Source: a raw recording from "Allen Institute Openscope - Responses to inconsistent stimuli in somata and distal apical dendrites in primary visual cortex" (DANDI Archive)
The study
Mice were habituated to repeating, consistent visual sequences; inconsistent events were then introduced over three or more sessions of two-photon calcium imaging in primary visual cortex. Each mouse was imaged in one plane: cell bodies or distal apical dendrites of layer 2/3 or layer 5 pyramidal neurons.

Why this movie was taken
It is one of 50 sessions from 13 mice, collected to compare responses to pattern-violating stimuli across compartments and with experience; the excerpt was not chosen for what it shows and may be uneventful. Awake head-fixed male mouse 433458 (Rbp4-Cre_KL100;Camk2a-tTA;Ai93, 111 days old), session 3 of 4. One panel: GCaMP6f fluorescence (brighter when calcium rises) in layer 5 cell bodies, 375 µm deep. Squares flow leftward (temporal to nasal) at 50 degrees/s throughout; 25% reverse direction from 12.1 to 15.1 s. The mouse runs intermittently until about 12 s, then mean speed is 0; pupil diameter goes from about 0.7 mm early to about 0.4 mm from 20 s on. 160 frames, 0 to 47.58 s, each averaging 9 raw frames (about 0.3 s), so fast transients are blurred. Single plane, motion-corrected, lightly smoothed, fixed contrast; 0.781 µm per pixel (field about 387 µm); may be rotated or mirrored.

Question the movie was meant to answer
Does fluorescence of layer 5 cell bodies change during the clip, in which cells and when, and is any change related to the inconsistent flow or to running and pupil size?

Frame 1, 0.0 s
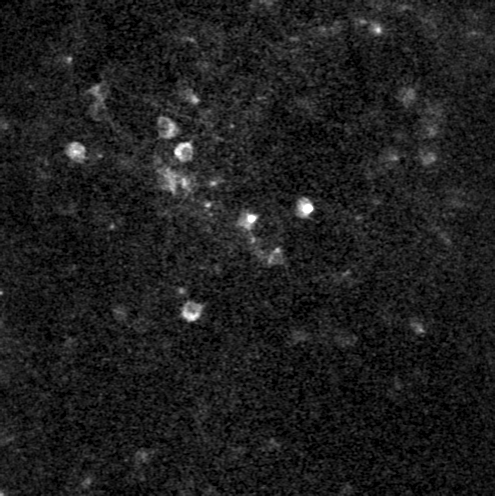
These are layer 5 pyramidal neurons of primary visual cortex, the output layer that sends visual signals to other cortical areas, striatum, thalamus and midbrain. Rbp4-Cre restricts GCaMP6f to them. When such a cell fires, voltage-gated channels admit calcium, the indicator binds it and brightens, then dims over some hundreds of milliseconds as calcium is cleared. Their basal dendrites collect local and feedforward input, while the apical tuft near the surface receives feedback; neuromodulators linked to running and arousal adjust their gain. The experiment asks whether reversing an otherwise steady flow evokes a mismatch response, and whether behavioural state explains any change instead.

At the start the mouse is running intermittently with a wide pupil, and the flow is still consistent. About half a dozen somata, roughly 15 µm across, stand out; several are rings with dark centres, as expected when the indicator is kept out of the nucleus. Two cells carry a compact, very bright spot, possibly an apical trunk base or accumulated indicator. Smaller points are probably dendrites crossing the plane, and the fainter blurs somata partly out of focus. Most of the field is dim, fitting sparse labelling or low calcium. One frame cannot separate recent firing from high expression, so these brightnesses are only a baseline.

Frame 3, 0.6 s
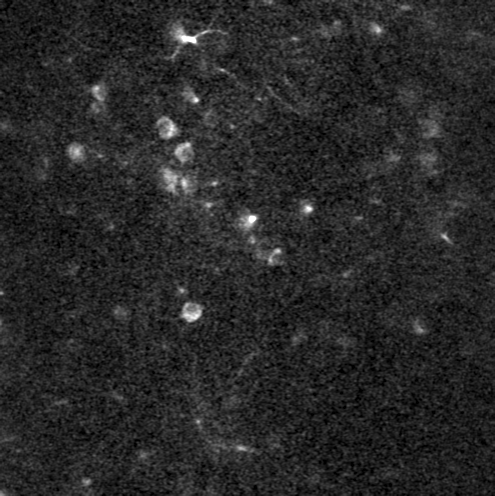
A layer 5 neuron near the top edge has probably just fired a burst. It was dark at the start, but within 0.3 s its proximal process and thin branches fill with signal, and at 0.6 s a blurred glow, probably its soma slightly out of focus, has strengthened beside them. Back-propagating action potentials opening dendritic calcium channels would explain this, though the frames cannot resolve spikes. Thin processes nearby and a short segment at the opposite flank also light up by 0.3 s. Another set, in the previously dark lower field, appears only at 0.6 s, suggesting a separate cell became active later.

Meanwhile, one spot-bearing soma and two other bright somata fade, consistent with calcium clearing after earlier firing. That cell's spot shrinks too, so it is not purely static accumulated indicator. Most somata hold their outlines, but a few change shape, so running-related depth shift may contribute. The flow is still consistent, so this is not a reversal response.

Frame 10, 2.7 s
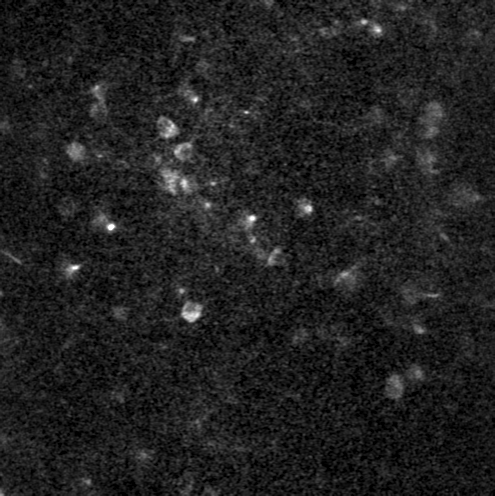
Several layer 5 neurons scattered across the field become active almost together at about 2.4 s, while the earlier bursters clear their calcium. The top neuron's branches fade by 1.2 s and only a dim stub of its proximal process remains, as expected for GCaMP6f after a brief burst. The lower-field processes peak at 0.9 s and are nearly gone by 1.8 s, supporting a separate, later-firing cell.

On the left flank, one neuron's compact spot lights up at 1.8 s. By 2.4 s it is stronger and a long thin process shows beside it. In that same frame a second left-flank cell, a soma with dendrites right of centre and a previously dark lower-right soma all brighten; most are still raised at 2.7 s. The steady ring-shaped somata argue against a depth shift. Shared input or running-related arousal could align these cells, but so could chance. The flow is still unreversed, so mismatch cannot explain it.

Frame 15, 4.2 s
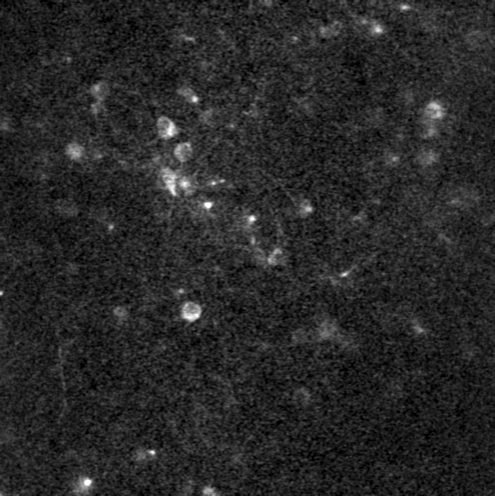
One of the ring-shaped layer 5 neurons in the upper-left cluster probably fires a brief burst. Its soma flares at 3.6 s, with thin dendrites lit up radiating from it, while its nucleus stays darker. Spikes spreading back into the basal dendrites would explain this. By 3.9 s the dendrites are almost invisible, and by 4.2 s the soma is near its earlier level as calcium is cleared. The neighbouring ring-shaped soma barely changes, so neither a depth shift nor a cluster-wide input is likely.

The group active at 2.4 s falls silent: both left-flank cells and the lower-right pair fade over roughly a second. Other cells take over. A lower-left soma with its spot brightens from 3.9 s, and a right-flank soma, a spot below the cluster and a long thin lower-left process stand out at 4.2 s. Activity thus passes between sparse, mostly different cells during unreversed flow. Running or visual drive may contribute, but the staggered timing argues against one common trigger.

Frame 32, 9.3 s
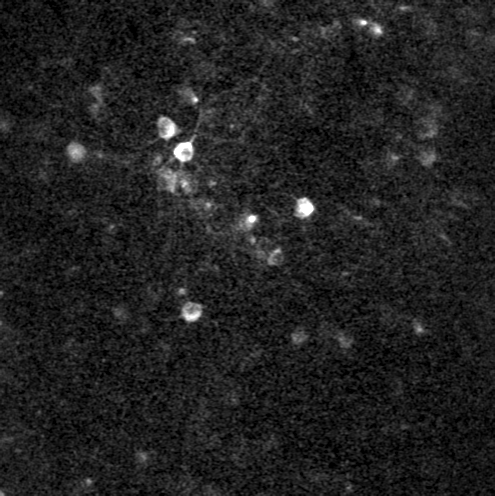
Individual layer 5 neurons keep taking turns firing, probably in brief bursts, and at least two fire twice. The soma right of centre flares at 5.1 s with a thin dendrite lit beside it, returns close to its starting level by 7.5 s, then flares again from 8.7 to 9.3 s. The top-edge neuron that burst at the start fires again at about 6.0 and 7.8 s, its thin branches lit by 5.7 s. A left-flank soma peaks at 6.6 s and dims gradually. The upper ring-shaped soma of the upper-left cluster saturates at 7.5 to 7.8 s, with several dendrites filling as spikes probably spread into them. Its lower neighbour stays near baseline then, but flares at 9.3 s around a darker nucleus, with a process lit above it.

Adjacent cells thus fire more than a second apart, so they probably receive different effective input or differ in excitability. A soma in the lower field fires at 7.8 s, and both left-flank cells of the 2.4 s group brighten again near 7.5 s, more weakly, so some shared input is possible, though so is chance. The ring-shaped somata below the centre stay almost constant, which makes a depth shift unlikely. The flow has not yet reversed, so these events show how strongly activity varies before any mismatch, with running and the wide pupil possible contributors.

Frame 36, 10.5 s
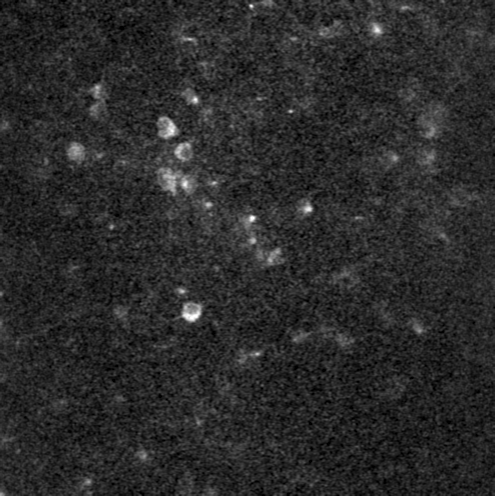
The two layer 5 neurons that flared together have stopped bursting and are clearing calcium, at slightly different rates. The lower ring-shaped soma of the upper-left cluster is still bright at 9.6 s but back to a dim ring by 9.9 s. Its process fades over the same period, as expected if the dendritic signal came from the same burst. The soma right of centre takes until about 10.2 s, with a bright spot on one side outlasting the rest of the cell. A larger calcium load or a few later spikes could explain the lag.

Elsewhere, small dendrite-like structures light up briefly: a point above the centre at 9.6 to 9.9 s, and a short lower-centre segment that peaks around 10.2 s and is fading by 10.5 s. Their parent somata are not identifiable, so local dendritic calcium and back-propagating spikes cannot be separated. The ring-shaped soma below the centre remains nearly steady. The flow is still unreversed, so this lull precedes any mismatch.

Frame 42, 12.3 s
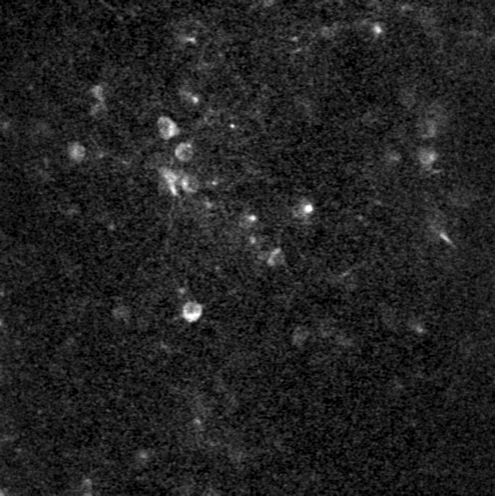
A layer 5 neuron just below the two ring-shaped somata of the upper-left cluster probably fires a strong burst. At 11.1 s its soma flares and dendrites fill in all directions, as back-propagating spikes opening calcium channels would produce; by 11.4 s the dendrites have almost vanished and the soma has dimmed sharply. A left-flank soma brightens with it, but the adjacent ring-shaped somata do not, so tissue movement is an unlikely cause.

The soma right of centre starts another flare, stronger through 11.7 s and fading by 12.3 s, perhaps from a longer spike train. A bright ring-shaped soma farther below the cluster, nearly steady until now, also rises, to almost twice its earlier level at 11.7 s, with a fine process beside it, then recedes, so it is active too. The dimmer ring just below the centre stays steady.

Flow reverses at 12.1 s, as running stops. At 12.3 s a right-flank soma and a nearby process brighten, and the burster's lower process lights again. One frame cannot separate mismatch, the end of running and ongoing sparse firing; the larger flares all began before reversal.

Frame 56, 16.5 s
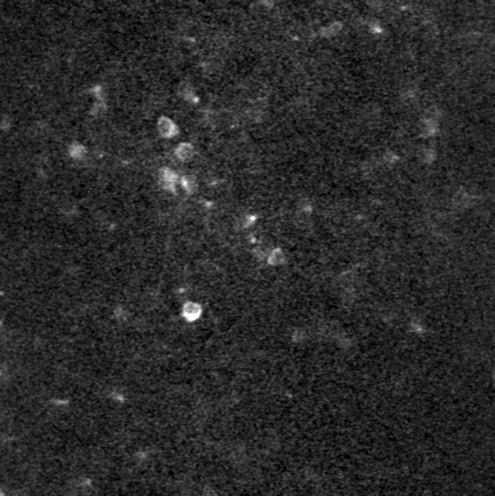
Reversed flow does not recruit the layer 5 population together, but one structure is active through most of it. The lower process of the neuron just below the ring-shaped pair, lit from 12.3 s, stays raised until about 14.1 s. It is brightest at 13.2 to 13.5 s, when thin dendrites fan out beside it and a compact spot to its lower right flashes. This looks like repeated firing, either by the cell that burst at 11.1 s or by an overlapping neighbour, because the earlier burst filled the soma and this activity mainly the process. The right-flank soma and its nearby process are already dim at 12.9 s. The soma right of centre dims at 12.9 s, flares more weakly than before at 13.8 to 14.4 s, rises briefly near 15.3 s, then clears calcium to near background by 16.5 s. A thin dendrite to the left of the lower process and a lower-left soma light up at 13.8 s. The lower ring-shaped soma follows at 14.4 s and recovers by 15.0 s, while its upper neighbour hardly changes.

The lower process matches the reversal best in time, but its site had already fired before reversal and running stops at the same moment, so mismatch remains unproven. The soma right of centre had also flared repeatedly before. Consistent flow returns at 15.1 s; two lower-left structures, probably dendrites, are lit at 16.5 s. With running stopped, sparse firing continues, so it does not require ongoing locomotion.

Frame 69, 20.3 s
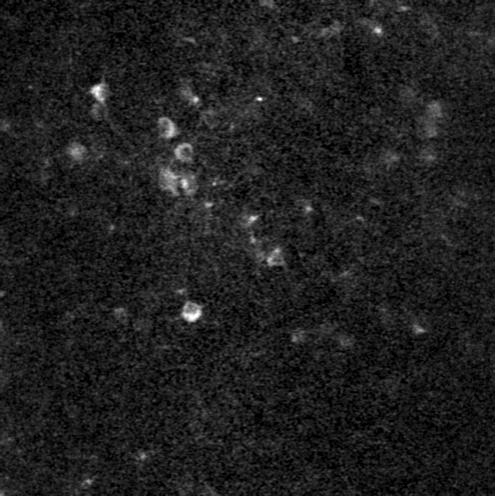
A layer 5 neuron on the upper left flank probably fires an intense burst, among the strongest events so far. By 19.5 s its soma saturates into a triangular pyramidal outline and several dendrites fill at once, one running over 100 µm past the ring-shaped cells; soma and branches are still bright at 19.8 s. Back-propagating spikes opening dendritic calcium channels would explain this. By 20.3 s the dendrites have almost vanished while the soma stays raised, probably because thin branches clear calcium faster through their larger surface-to-volume ratio.

Other cells fire in turn, but fewer than while the mouse was running. The soma right of centre flares at 18.3 s, and the lower ring-shaped soma at 19.2 s; each subsides within about 0.6 s. The point above the centre lights at 16.8 to 17.1 s and again at 20.3 s.

Flow is consistent again, running has stopped and the pupil is narrowing, so strong bursts need neither reversal nor running. The flare at 18.3 s further weakens the mismatch reading of that cell's flare during reversal.

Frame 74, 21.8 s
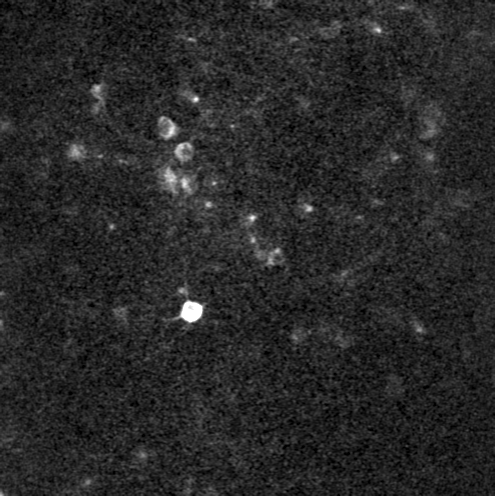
A layer 5 neuron below the upper-left cluster probably fires an intense burst, the strongest event of this interval. It stays a ring with a darker nucleus through 21.2 s. By 21.5 s its soma saturates and at least three dendrites fill, one extending about 35 µm toward the cluster, consistent with spikes spreading back from the soma. At 21.8 s that long branch and the lower one have nearly vanished while the soma remains saturated, again suggesting faster clearance in thin branches; clipping hides the true somatic peak. The ring-shaped somata nearby barely change, so a depth shift is unlikely.

The upper-left-flank burster clears much of its remaining calcium over the same 1.5 s, and the point above the centre fades by about 21.2 s. A small, probably dendritic point on the left lights at 21.2 to 21.5 s, then dims. Consistent flow has continued for over six seconds without running, so this burst is probably ongoing sparse firing, although visual drive remains possible.

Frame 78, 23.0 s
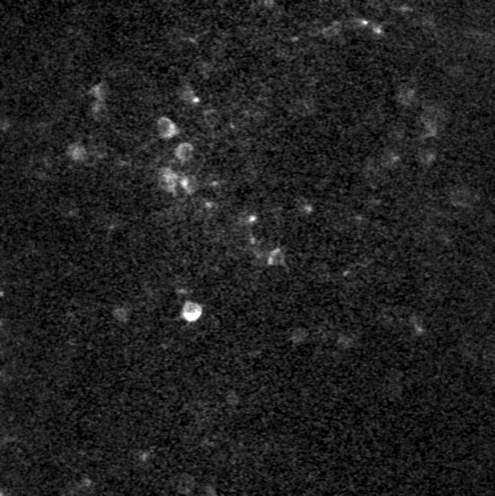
The burster below the upper-left cluster is slowly clearing a large calcium load. Its soma is still clipped almost throughout at 22.1 s, then the nucleus re-emerges as a darker patch from about 22.4 s. By 23.0 s only the cytoplasm along the lower side remains saturated, probably because the plane cuts the nucleus off-centre. The dendrite stub above it dims by 22.4 s. This recovery takes well over a second, against about half a second for several earlier flares, so the burst was probably longer or stronger; a few later spikes could also prolong it.

Other neurons are briefly active. A lower-right soma brightens at 22.1 s and fades over the next half second. The bright-spotted soma right of centre rises modestly at 22.4 s and subsides by 23.0 s. A process tens of micrometres long near the top edge lights at 23.0 s, probably a dendrite. With flow consistent and the mouse still, this staggered activity again favours ongoing sparse firing.

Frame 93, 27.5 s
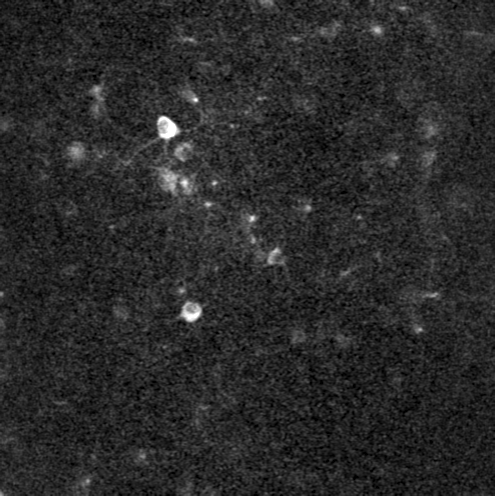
Layer 5 somata stay mostly quiet for about four seconds, until the upper ring-shaped neuron of the upper-left cluster probably fires a strong burst. It is still a dim ring at 26.9 s. By 27.5 s its cytoplasm saturates around a greyer nucleus, and a thin dendrite lights for about 35 µm toward the lower left, with a fainter one below, as back-propagating spikes would produce. This cell also flared near 7.5 s. Its lower neighbour barely changes, which argues against a depth shift or input driving the whole cluster.

The burster farther below clears most of its calcium by about 23.9 s, then probably fires again more weakly: its soma rises to about one and a half times its resting level at 24.5 to 24.8 s and settles again over the next two seconds, with its nucleus clearly ringed by 27.5 s. The point above the centre lights at 23.9 s and again at 26.6 to 26.9 s, dimming between, so it recurs independently of the new burst. A short, probably dendritic segment at lower right appears at 27.5 s.

Flow is consistent, the mouse still and the pupil narrow, so strong firing persists without reversal, running or a wide pupil; visual drive remains possible.

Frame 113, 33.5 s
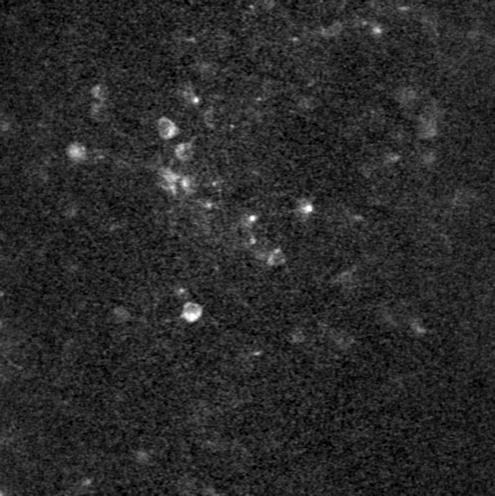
Three layer 5 neurons probably fire strong bursts in turn, each while the others are near rest. The upper ring-shaped neuron ends its burst first: its dendrites are gone and its soma is far dimmer by 28.4 s. At 28.7 s its lower neighbour saturates around a darker nucleus, with a thin process lit above it, and is close to baseline by about 29.6 s. At 30.8 s the ring-shaped burster farther below the cluster flares to nearly twice its resting level and recovers within about 0.6 s; a point just above it is also brighter near then and may be its dendrite. At 31.7 s a left-flank soma saturates and fills at least two thin dendrites toward the cluster. They are nearly gone at 32.0 s while the soma is still clipped, and the soma then clears its calcium over the next second or more.

Blurred somata at lower right and thin dendrites near them light up around 31.1 s. The soma right of centre, down to a faint spot at 30.5 s, flares more weakly at 32.6 s, dips, and is rising again at 33.5 s.

The two ring-shaped neighbours again fire about a second apart, so a depth shift or cluster-wide drive is unlikely. Without reversal or running, recurrent sparse firing continues; visual drive remains possible.

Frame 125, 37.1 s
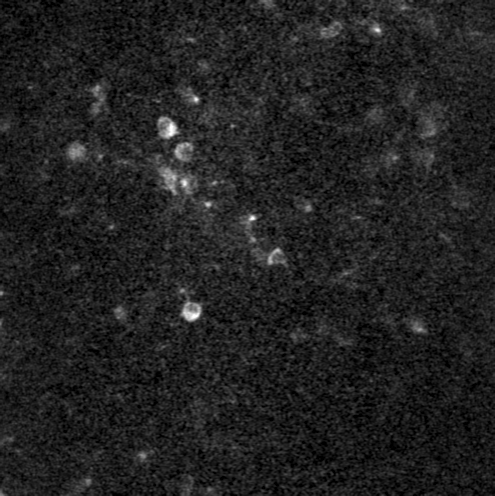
Two layer 5 neurons probably fire strong bursts about 0.6 s apart after the soma right of centre peaks again at 33.8 s and clears its calcium. At 34.7 s a lower-left soma, previously a faint blur, brightens sharply and fills branching dendrites on two sides; by 35.3 s these have vanished and the soma is dim. The upper ring-shaped neuron then saturates at 35.3 s with several dendrites lit, including one of about 35 µm toward the lower left, apparently the same branch that filled at 27.5 s. The branches are gone by 35.9 s, while the soma clears calcium until about 37.1 s. Its lower neighbour rises at 35.3 s, but the burster's crossing dendrites may contribute.

The burster farther below the cluster rises by about a third at 35.3 s and is back at its usual level by about 36 s, so its bright ring looks like a steady resting signal on which flares ride. A faint thread now appears between it and the point above, so that point is probably its dendrite.

Flow is consistent and the mouse still, so bursts recur without reversal or running.

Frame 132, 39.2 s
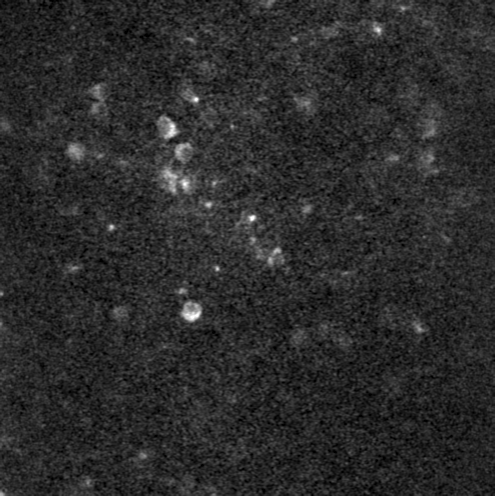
A layer 5 neuron well to the right of the upper-left cluster probably fires a brief, strong burst. It is only a faint blur at 37.7 s, but at 38.0 s its soma brightens and thin dendritic segments light above, below and to the left, with others more than 100 µm away, which may be its own or another cell's. This is consistent with spikes spreading back from the soma. Some branches are still visible at 38.3 s and almost all have vanished by 38.6 s, while the soma dims toward its earlier level over the next second or so.

The recurrent point above the centre lies in line with one lit dendrite, but it is dark at 38.0 s, lights at 38.3 s, is brightest at 38.6 s and is gone by 39.2 s. A soft glow beside it brightens with it, so it more probably belongs to a separate, out-of-focus cell than to the burster; a delayed local dendritic event remains possible.

A ring-shaped soma near the top edge fades after 37.4 s, while a small left-flank point, probably a dendrite, brightens by 39.2 s. The ring-shaped cluster cells barely change, arguing against a depth shift. Flow remains consistent and the mouse still, so sparse firing continues without reversal or running.

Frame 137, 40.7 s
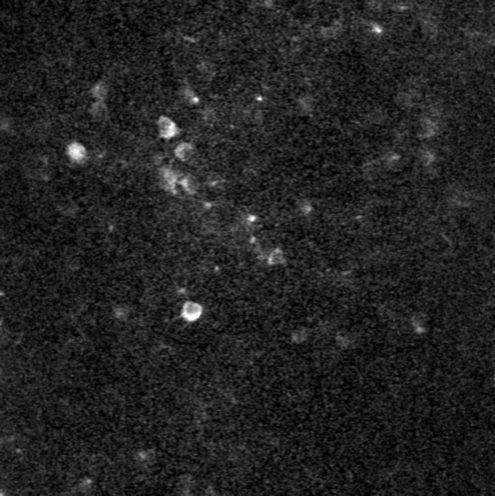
Two layer 5 neurons probably fire strong bursts 0.3 s apart. At 39.8 s the upper ring-shaped neuron saturates around its darker nucleus, and its lower-left dendrite fills again for about 35 µm, apparently the branch lit at 27.5 and 35.3 s. The soma is almost back to baseline by 40.4 s. A left-flank neuron, the one that burst at 31.7 s, follows at 40.1 s: its soma saturates, and at least two long thin dendrites fill, extending about 70 µm toward the cluster. These vanish by 40.4 s while the soma stays saturated, then partly clears its calcium by 40.7 s.

The bright-spotted soma right of centre rises modestly at 40.1 s. The lower ring-shaped soma stays steady, so a depth shift is unlikely.

The point above the centre lights at 40.7 s while the neuron that burst at 38.0 s does not brighten clearly, which again suggests the point belongs to another cell; local dendritic calcium is another possibility. Flow remains consistent and the mouse still, so shared visual drive or chance could explain the close timing.

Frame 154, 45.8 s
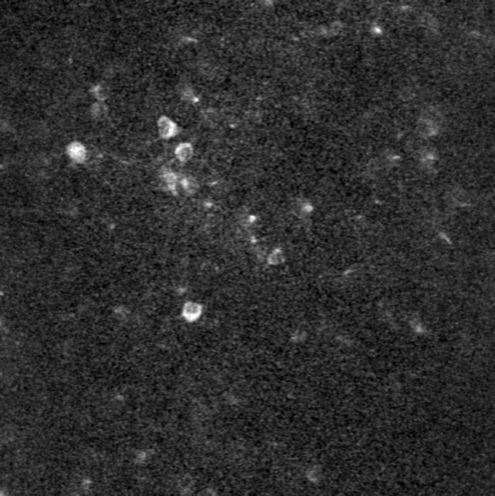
The lower ring-shaped layer 5 neuron of the upper-left cluster probably fires two bursts close together, then a third. Its cytoplasm is bright around a darker nucleus at 41.6 s and again at 42.5 s, with a partial dip between, then dims by 43.1 s and is close to baseline by 44.0 s as calcium is cleared. At 45.5 s it flares again, and it has mostly recovered by 45.8 s. Its upper neighbour barely changes, so a depth shift or cluster-wide drive is unlikely.

The left-flank burster clears most of its calcium by about 42.5 s and stays dim through 44.9 s. By 45.8 s its soma has brightened again, with only a faint thin process toward the cluster, perhaps because this burst is smaller than the one at 40.1 s.

The soma right of centre flares again at 42.8 s, shows a smaller rise near 44.0 s, fades by 44.9 s and is modestly raised at 45.8 s. A short right-flank segment, probably a dendrite, also lights at 45.8 s. Under consistent flow, with the mouse still, the same few cells keep firing at staggered times.

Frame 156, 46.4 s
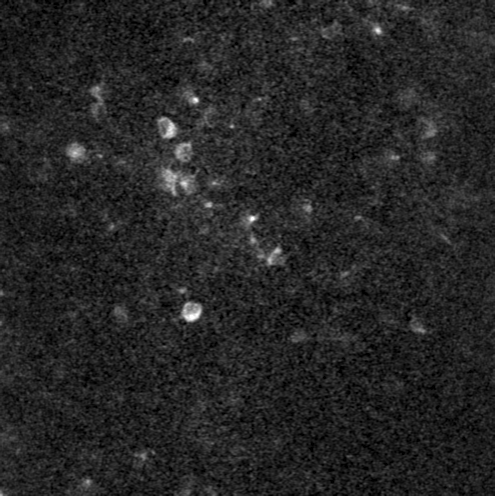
Several layer 5 neurons stop firing, or nearly so, and clear calcium, with no new somatic burst visible. The left-flank burster dims by 46.1 s and further by 46.4 s, and its faint process toward the cluster is almost lost. The soma right of centre falls back over the same 0.6 s, as do the right-flank segment and a small structure near the bottom edge.

What looks like the recurrent point above the centre flashes at 46.1 s and is nearly gone by 46.4 s. No soma in focus flares with it; a brief dendritic event or a spike in an out-of-plane cell would fit.

By 46.4 s, the ring below the centre shows a bright bar and the burster below the cluster looks more filled, without a clear rise in either. A slight depth shift is a likely cause and may exaggerate some dimming, although the left-flank decline began earlier. Flow is consistent and the mouse still, so neither reversal nor running explains this lull.

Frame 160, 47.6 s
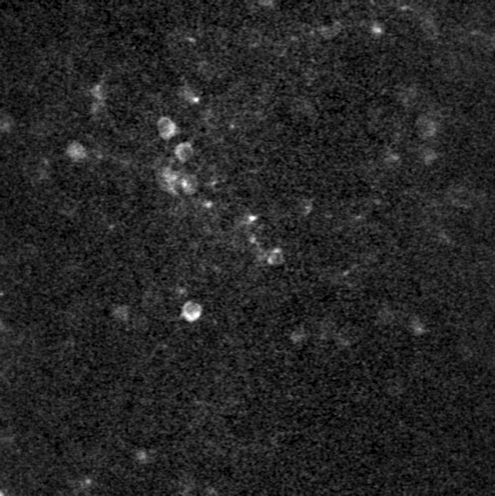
The layer 5 population stays mostly quiet as the clip ends, with one clear new event. A soma high on the right flank, a faint blur at 46.4 s, brightens at 46.7 s, is already dimmer at 47.0 s and returns to about its starting level by 47.3 s, probably after a few spikes; no dendrites visibly fill. The right-flank dendritic segment keeps clearing calcium and is almost lost by 47.6 s, while the left-flank burster dims only slightly. The ring below the centre regains its open outline without clearly brightening or dimming overall, which supports a small, transient depth shift rather than firing.

Across the clip, individual layer 5 neurons fire sparsely and mostly at staggered times, with several bursting repeatedly. Calcium events are roughly three to five times more frequent in the first 12 s, while the mouse runs intermittently with a wide pupil, than after 16 s, so activity falls as running stops and the pupil narrows. Strong bursts still occur long afterwards, so neither state is required. No population response marks the reversal. With one transition and one reversal, state, passing time and a weak mismatch effect cannot be separated, nor can drive from the continuing flow.

